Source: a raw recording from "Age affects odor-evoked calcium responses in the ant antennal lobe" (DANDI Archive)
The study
The authors image odour-evoked calcium signals in living clonal raider ants (Ooceraea biroi) and ask whether odour coding differs between nurse-like ants about two weeks old and forager-like ants about two months old. Ants received general odorants, alarm pheromones or paraffin oil solvent.

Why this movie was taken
It is one of many recordings in that collection, not chosen for what it shows. An 18-day-old worker (young group) is given 48% propionic acid, a general odorant, triggered from 2.4 to 7.4 s. GCaMP6s, brighter when calcium rises, is in Orco-positive olfactory sensory axons in the glomeruli. Two-photon imaging of the right antennal lobe; up is lateral, right anterior. Top row: mean of 4 planes 25-70 µm deep; bottom row: mean of 4 planes 85-130 µm deep. Left: fluorescence, contrast set separately per row. Right: dF/F against the first 3 volumes (dark grey no change, brighter a rise, black a fall). 40 volumes, 1.21 s apart, 0-47.18 s; 0.385 µm per pixel. Only 8 of 33 planes are used, so some glomeruli are missed. Planes are aligned in x and y only; depth shifts can cause flicker or lobe-wide mottling, and bleaching slow dimming.

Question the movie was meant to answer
Does calcium in the glomeruli change around the odour delivery, and if so where, when and for how long?

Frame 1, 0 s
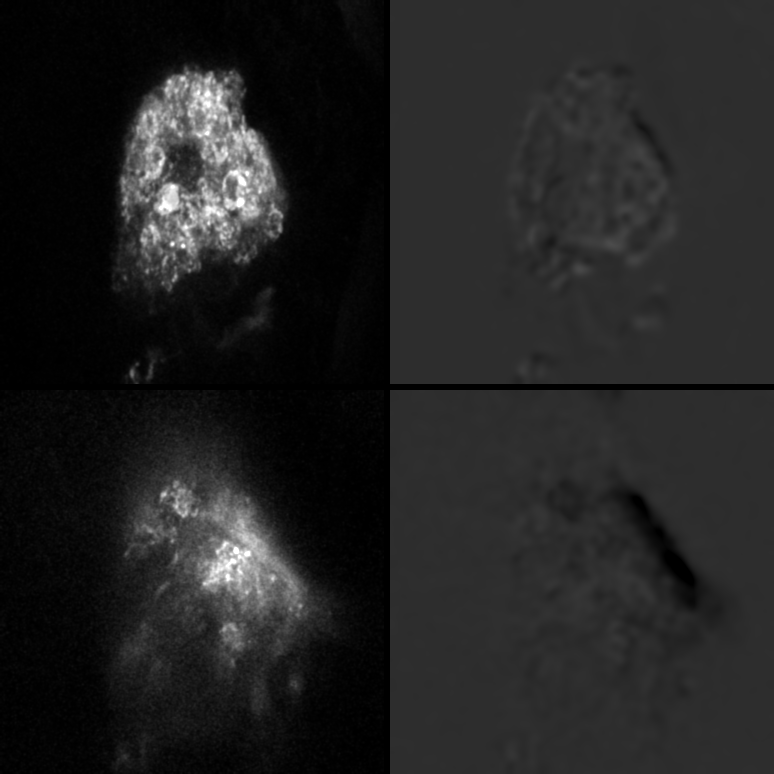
Olfactory sensory neurons in the antenna send their axons into the antennal lobe, where they end in glomeruli, small knots of neuropil in which they synapse onto projection neurons and local interneurons. In clonal raider ants, other work counts roughly 500 glomeruli, each thought to collect axons from neurons sharing a receptor. Odour binding opens receptor channels that contain Orco; the resulting spikes admit calcium into the axon terminals, and GCaMP6s brightens there. Propionic acid will test which of these input channels respond, and for how long.

The lobe is now at rest, before the odour trigger. In the shallow planes, packed axon terminals outline many glomeruli, some ring-like and a few especially bright; this resting brightness could reflect sensor expression, axon density or baseline calcium. A dark gap among them lacks labelled terminals. Deeper, fewer clusters are distinct, probably partly because tissue scatters light.

No glomerulus shows a discrete calcium rise: dF/F is nearly flat, with only faint, fine texture. The black strip along the anterior-lateral margin, strongest in the deep planes, follows the lobe's edge rather than a glomerulus, so it probably reflects tissue movement during the baseline volumes rather than a real fall in calcium.

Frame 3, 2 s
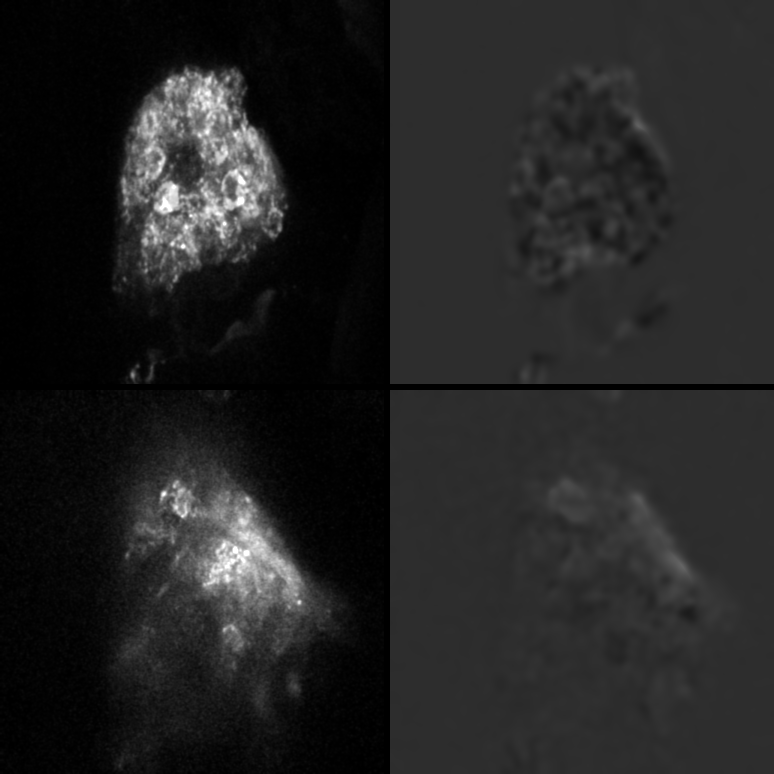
The olfactory axons are still essentially at rest. This volume falls right at the odour trigger and is the last of the three that define the baseline, so propionic acid has probably not yet reached the antenna in an effective amount.

No glomerulus shows a clear calcium rise. The shallow terminals show only mottled, mostly slight dimming across the whole lobe, while a thin strand medial to it changes outline, as expected if the brain shifted slightly in depth. The anterior-lateral margin turns from strongly dark to faintly bright as a continuous strip. This supports the earlier reading of tissue movement, because one displaced baseline volume makes the other two look relatively bright.

One deep lateral glomerular cluster is faintly brighter than before, but its internal pattern also changes. It was slightly dark in the earlier volumes, so a depth shift explains it at least as well as spontaneous or very early odour-driven activity. Only a larger rise that lasts after the trigger would show a response there.

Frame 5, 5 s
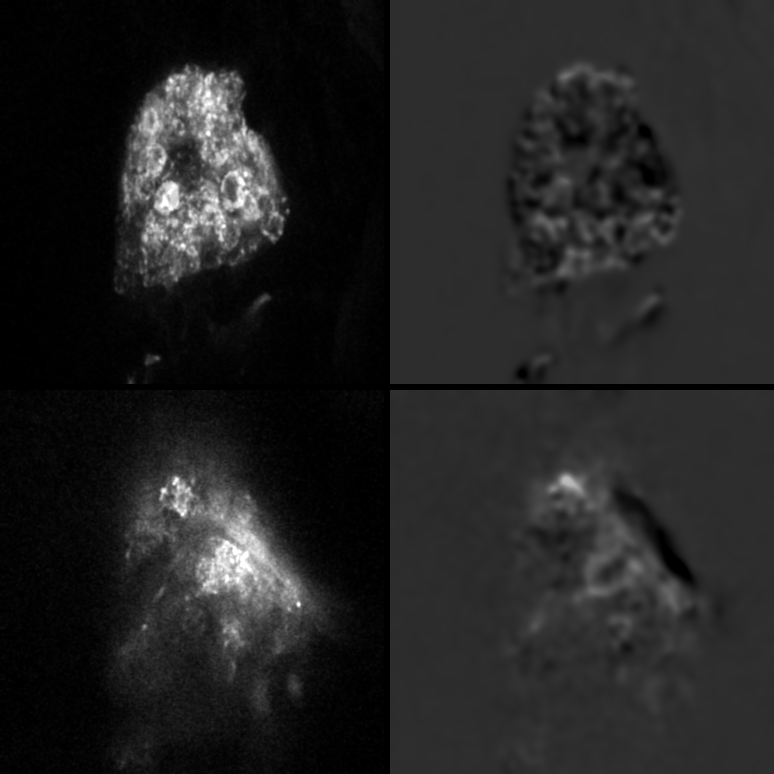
The whole antennal lobe has shifted about halfway through odour delivery, so any propionic acid response in the axon terminals cannot yet be separated from movement. Between 4 and 5 s the shallow glomeruli develop stronger, intermixed light and dark mottling, and the strands medial to the lobe shrink to short fragments, as if a different depth is now in view. The deep anterior-lateral margin turns strongly dark again, as in the first volume. The ant may be moving in reaction to this acidic odour, but a spontaneous movement would look the same.

Two deep glomerular clusters are the best candidates for a calcium rise. The lateral one brightened modestly by 4 s and more by 5 s, but now mainly along its lateral edge. The central one brightens around its rim while its core does not, and its outline looks broader. Such edge patterns fit displacement better than terminals filling with calcium, though a weak response could lie beneath. Persistence once the tissue settles would help decide.

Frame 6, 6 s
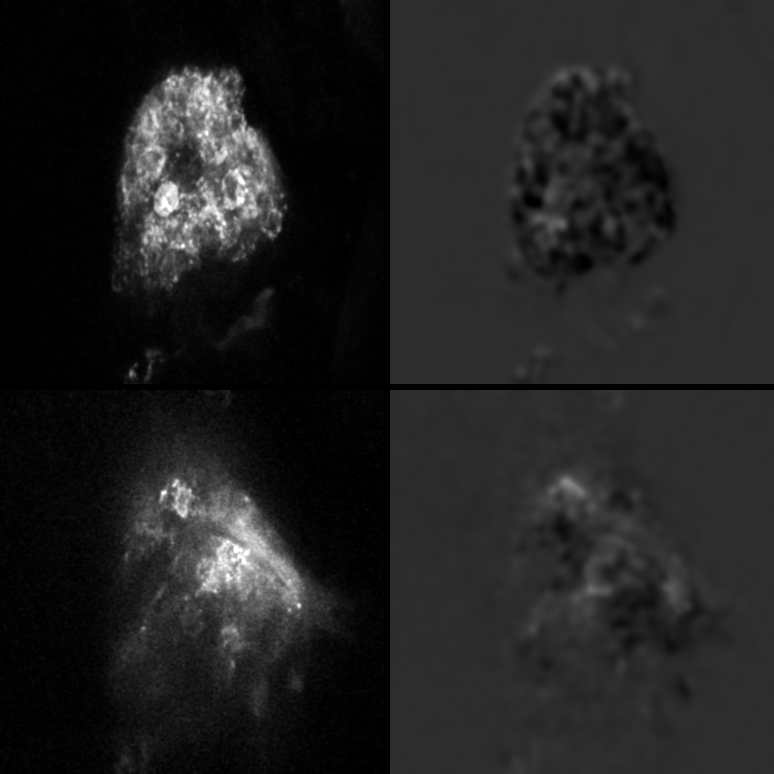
The shallow axon terminals begin to lose signal during the second half of odour delivery: their mean falls from about 3% to 7% below baseline between 5 and 6 s, in a patchy pattern, and no glomerulus shows a clear rise. The strands medial to the lobe change shape, so the tissue still moves, but the lobe's overall pattern comes closer to its baseline view than at 5 s and the anterior ring-shaped glomerulus keeps its outline. Displacement away from baseline therefore explains this loss less easily than the mottling at 5 s. In flies, some odours close receptor channels that are open at rest and silence the sensory neuron's basal firing (PMC5676773); propionic acid could be lowering terminal calcium in that way, though one small step cannot show it.

In the deep planes, the dark anterior-lateral strip has nearly vanished within one volume, again fitting tissue movement. The lateral cluster's bright edge outlasts it but is weaker than at 5 s, and tissue just medial to the cluster is dark. That pairing suggests displacement, though a small calcium rise remains possible. The central cluster keeps only a faint bright rim, which weakens its case as a responder.

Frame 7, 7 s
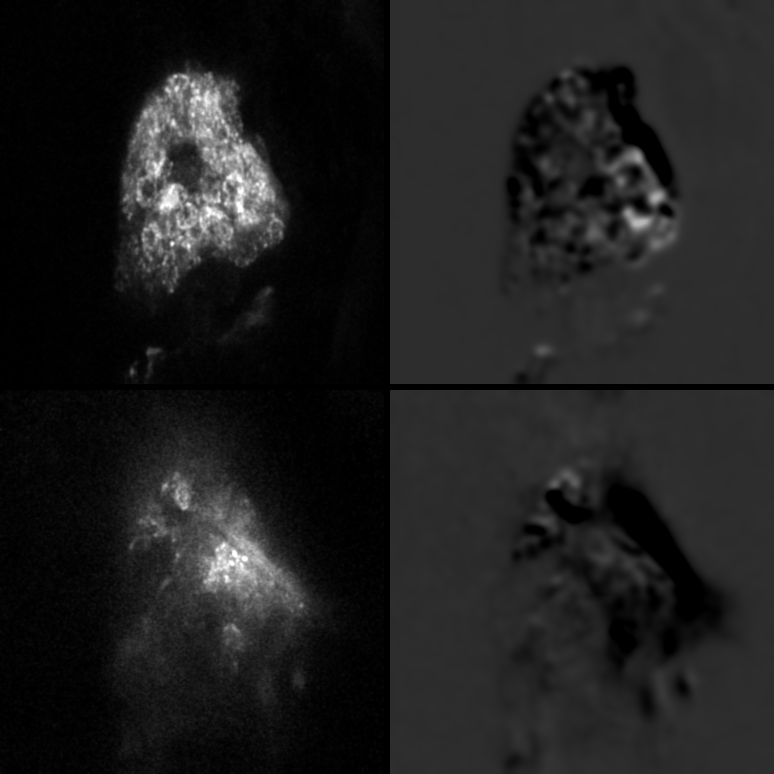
As odour delivery ends, the antennal lobe makes its largest shift so far, and the movement still hides any propionic acid response. The shallow planes now cut through different neuropil: the bright posterior glomerulus loses its sharp oval outline, several small ring-shaped glomeruli appear medially, and the gap without labelled terminals becomes better defined. The anterior-lateral margin turns black at both depths, now including the shallow planes. So broad a loss along the lobe's edge fits tissue moving away, perhaps as the ant reacts to the acid, rather than calcium falling in axon terminals.

A group of anterior shallow glomeruli gives the strongest rise there yet, around and beside the ring-shaped glomerulus. It is a new candidate for odour-driven calcium entry, but its dark neighbours and changed outlines could equally mean brighter terminals moved into view. The deep lateral cluster pairs its bright lateral rim with a black medial crescent, which strengthens the displacement reading. The central cluster shows no distinct rise.

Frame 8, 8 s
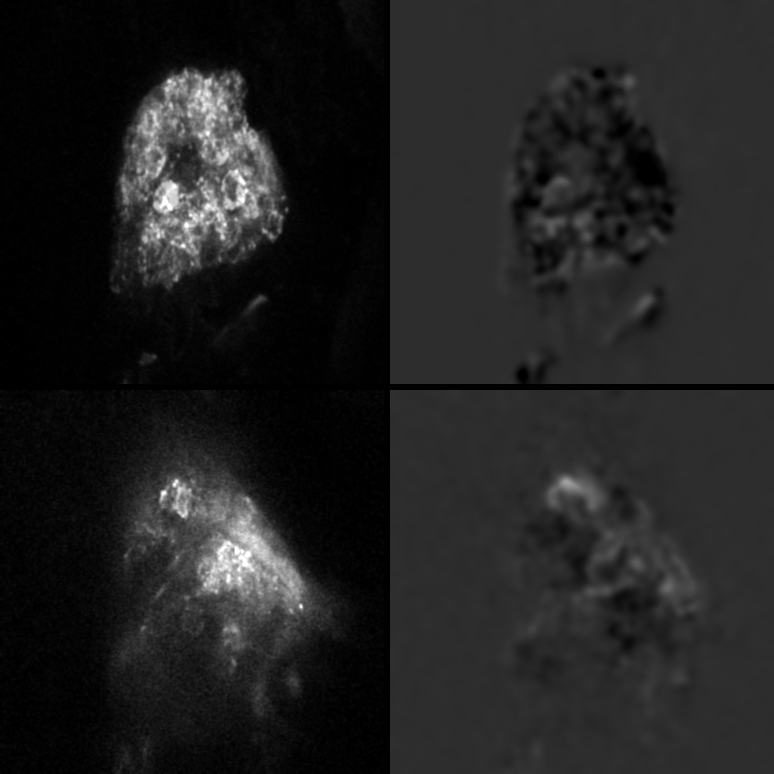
The antennal lobe has moved back toward its earlier position about a second after odour delivery ended, removing much of what looked like activity at 7 s. The shallow posterior glomerulus regains its compact oval, the anterior ring-shaped one is crisp again, and the black deep anterior-lateral margin has gone, even turning faintly bright. The anterior shallow group loses its rise within this one volume. GCaMP6s usually decays over a second or more, so a loss this abrupt, alongside restored anatomy, favours displacement over odour-driven calcium there.

The shallow terminals do not recover with the anatomy. They stay about 9% below baseline, and the neuropil along the anterior margin is about 25% below, so part of the loss that began during the odour is separate from the jump. Lowered terminal calcium or a small remaining depth offset could cause it.

The deep lateral cluster loses its black medial crescent but keeps a modest bright arch along its lateral side. This is weak evidence for a propionic acid response: the rise follows an edge rather than filling the cluster, and the same edge also brightens in this ant's recording with an alarm pheromone.

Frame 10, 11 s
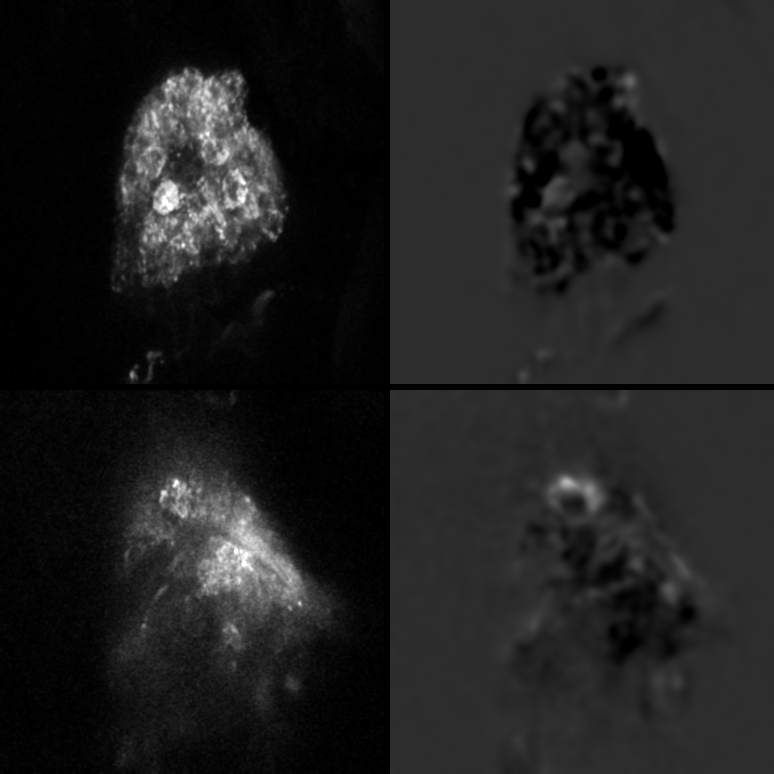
The shallow axon terminals keep losing signal after the odour: their mean falls from about 9% to 18% below baseline between 8 and 11 s, most deeply along the anterior margin. The loss spreads while the lobe stays nearly still to about 10 s, and continues through a small shift by 11 s, when the medial strands change shape. A second propionic acid recording from this ant dims at a similar pace and largely in the same places, while its alarm pheromone recording has lost only about 6% by then. Bleaching alone would not differ so much between odours. A real fall in terminal calcium is therefore a serious candidate, although a lobe shift provoked by the acid could also repeat.

The deep lateral cluster's bright arch persists, extending into a nearly closed ring about 3.5 s after delivery ended, while its core drops below baseline. In hornets, sensory axons penetrate each glomerulus's outer rim (PMC5469875); if that holds here, active terminals could give a ring, but a different section of the cluster or a loss confined to the core could too. The shallow posterior glomerulus stays near baseline or slightly above.

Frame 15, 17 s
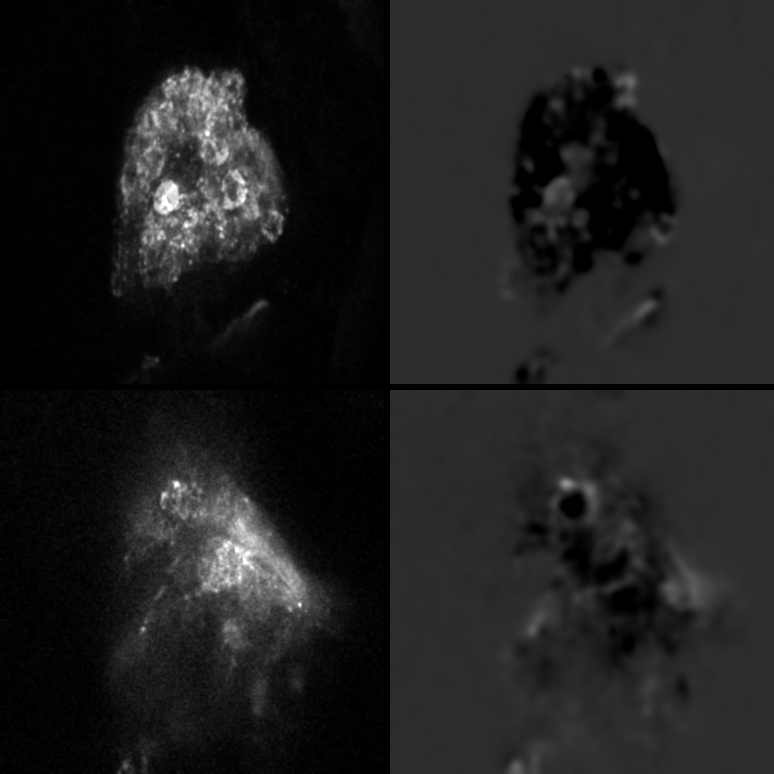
The shallow axon terminals sink further, from about 18% to 24% below baseline between 11 and 17 s, while the brain seems to rock in a repeating cycle. The strands medial to the lobe return to similar shapes about every three volumes (13 and 17 s match closely), perhaps from rhythmic muscle, gut or haemolymph pumping, possibly faster than this sampling shows. The dimming does not follow that cycle, so rocking alone cannot explain it. A repeat propionic acid recording from this ant dims equally and in nearly the same places, whereas its alarm pheromone recording loses only about 10% by now. The loss is therefore probably linked to this odour: fewer spikes and less calcium in the terminals, acid quenching the sensor, or a displacement the acid provokes.

The deep lateral cluster's core falls to about two thirds of baseline while its rim thins, leaving mainly a lateral spot. The same core dims to about half in the repeat and not at all with the pheromone, so chance re-sectioning is a weaker explanation than a change tied to the acid.

The shallow posterior glomerulus stays up to 10% above baseline, filling its oval. Its terminals may be spared, or a weak rise or better focus could offset the loss.

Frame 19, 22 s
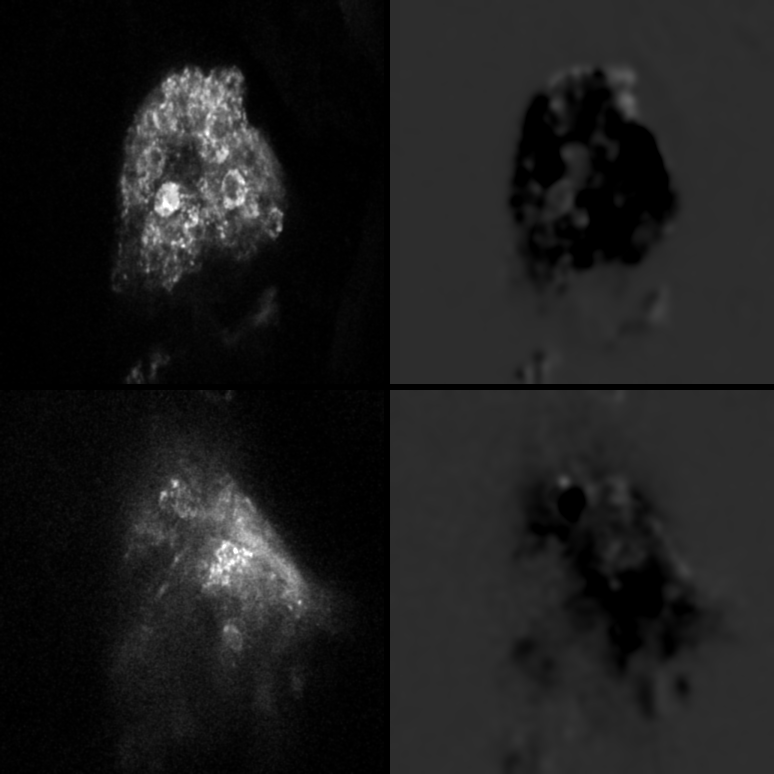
The shallow axon terminals reach their lowest level, about 28% below baseline near 19 s, and then level off through 22 s, about 15 s after propionic acid delivery ended. The deep terminals lag and continue down to about 19% below baseline at 22 s. The strands medial to the lobe hold their shape over 17-18 s, then shorten to a blurred patch that persists from 19 to 22 s, so the three-volume rocking cycle stops while the low signal remains. This slow, broad trough resembles the one in the repeat propionic acid recording and is far deeper than with the alarm pheromone. Suppressed terminal activity or an acid effect on the sensor could produce it; an acid-linked shift in depth is not excluded.

In the deep planes, a dark zone medial and anterior to the central cluster widens steadily, even after the strands settle. The cluster looks more granular and a small medial glomerulus gains a clearer outline, so some depth drift is probably added to the fall.

The deep lateral cluster's spot and arch brighten briefly at 18 s, then fade almost completely, leaving a core little more than half its baseline brightness. The shallow posterior glomerulus sinks back to baseline. Neither shows a sustained calcium rise.

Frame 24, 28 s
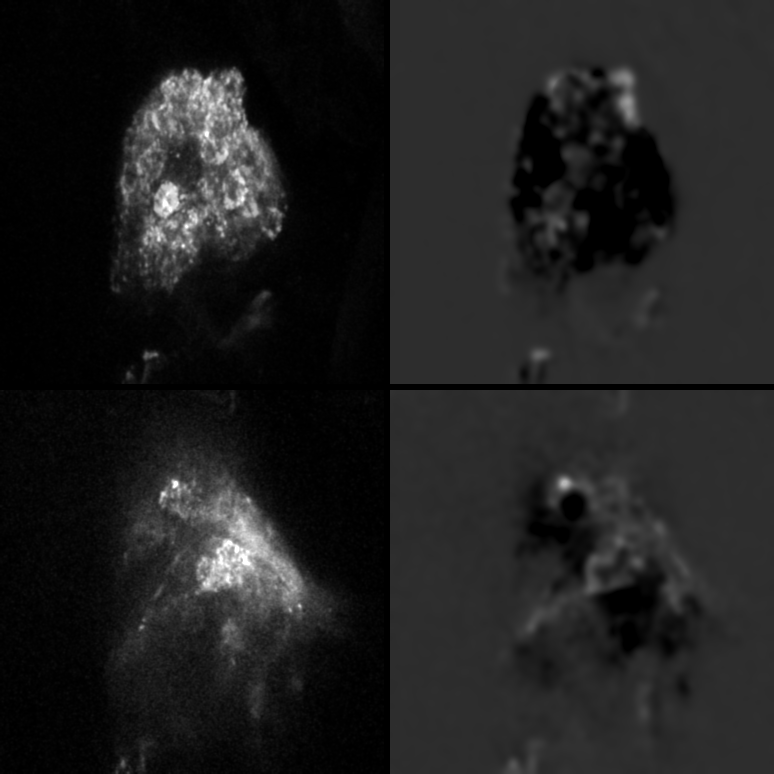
The axon terminals start to recover: between 22 and 28 s the shallow mean climbs from about 27% to 21% below baseline and the deep mean from about 19% to 5% below. Bleaching cannot reverse under continued imaging, so it is not the main cause of the trough. Recovery over many seconds would suit terminals regaining basal activity, or a sensor regaining brightness, as the acid clears; tissue relaxing back would look similar. The shallow posterior glomerulus stays about 5% below baseline with little change in shape.

Movement contributes at the last step. From 22 to 27 s most structures keep their outlines, but by 28 s the anterior ring-shaped glomerulus blurs slightly, the deep central cluster broadens with a bright rim, and a thin strand, probably an axon bundle, brightens again posterior-medially from it. Calcium entry would not redraw several structures at once, and the rim resembles the cluster's 5 s pattern, now without odour, which further weakens that early candidate.

The deep dark zone medial and anterior to the cluster shrinks by 24 s and partly regrows. The deep lateral cluster's spot returns and its core starts to refill. A patch along the shallow anterior-lateral edge brightens; its late timing and position favour a depth offset.

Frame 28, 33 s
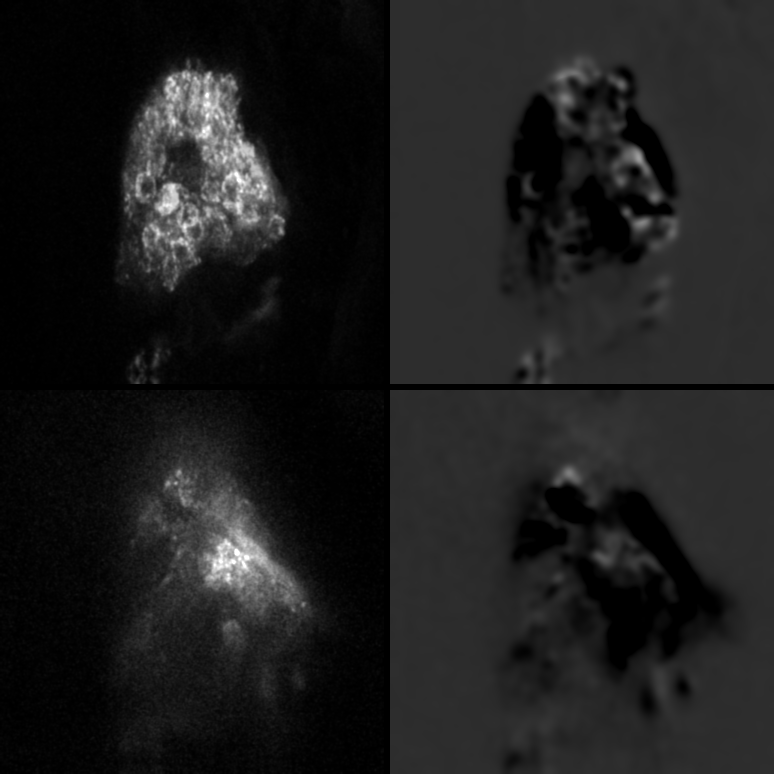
The antennal lobe holds fairly still from 28 to 31 s, then makes a large, abrupt shift by 33 s, about 25 s after propionic acid delivery ended. The view now closely repeats the 7 s one: small ring-shaped glomeruli emerge posteriorly in the shallow planes, the gap without labelled terminals sharpens, and the anterior-lateral margin turns black at both depths. The ant probably moved, or its brain was displaced internally. Since this now happens without odour, the 7 s shift need not have been a reaction to the acid.

The anterior shallow glomeruli brighten again around the ring-shaped one, as they did at 7 s, which makes odour-driven calcium entry there unlikely. The shallow anterior-lateral patch, steady until 31 s, turns mostly dark in one volume.

In the deep planes, the lateral cluster's bright spot and ring last from 28 to 31 s, then shrink to a small cap as the black core widens. The central cluster's weak, diffuse rise also contracts. Both changes coincide with the shift, so neither supports a late calcium response.

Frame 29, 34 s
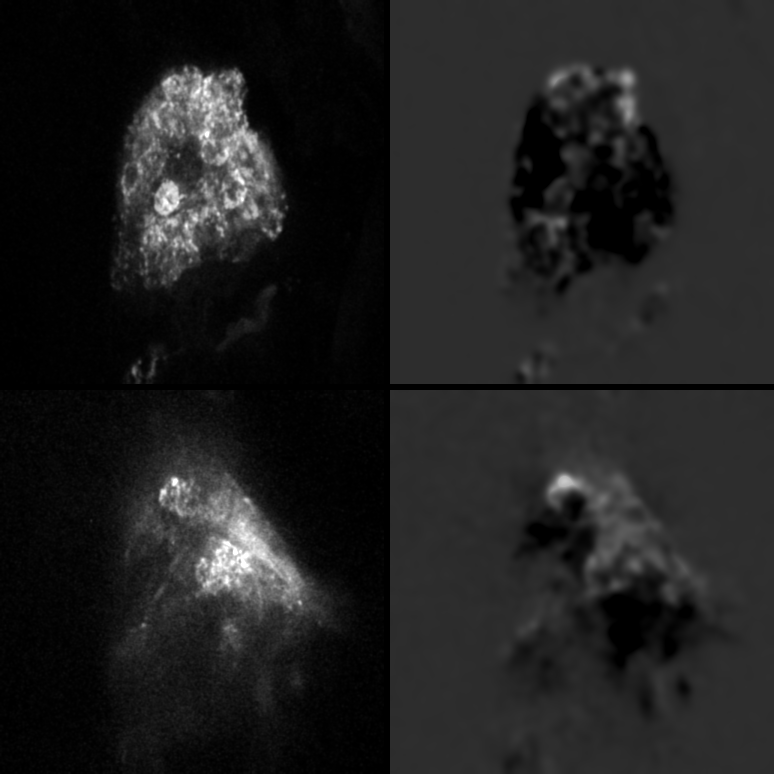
The antennal lobe springs back within one volume of its 33 s displacement, repeating the 7-to-8 s recovery, now about 27 s after propionic acid delivery ended. In the shallow planes, the posterior glomerulus is a crisp oval again, the small ring-shaped glomeruli behind it blur, and the strand medial to the lobe regains a curved outline. The anterior glomeruli lose their rise just as abruptly, which again fits displaced terminals better than calcium being cleared.

The deep anterior-lateral margin turns from black to mildly bright, and the rise spreads diffusely over the neuropil between this edge and the central cluster. Terminals sharing one receptor would be expected to light up a discrete glomerulus, so this broad gain probably reflects a new depth; the lobe has not returned exactly to baseline. The deep lateral cluster's cap brightens and wraps around a smaller black core. Real calcium entry could contribute, but the simultaneous lobe-wide change makes re-sectioning likelier.

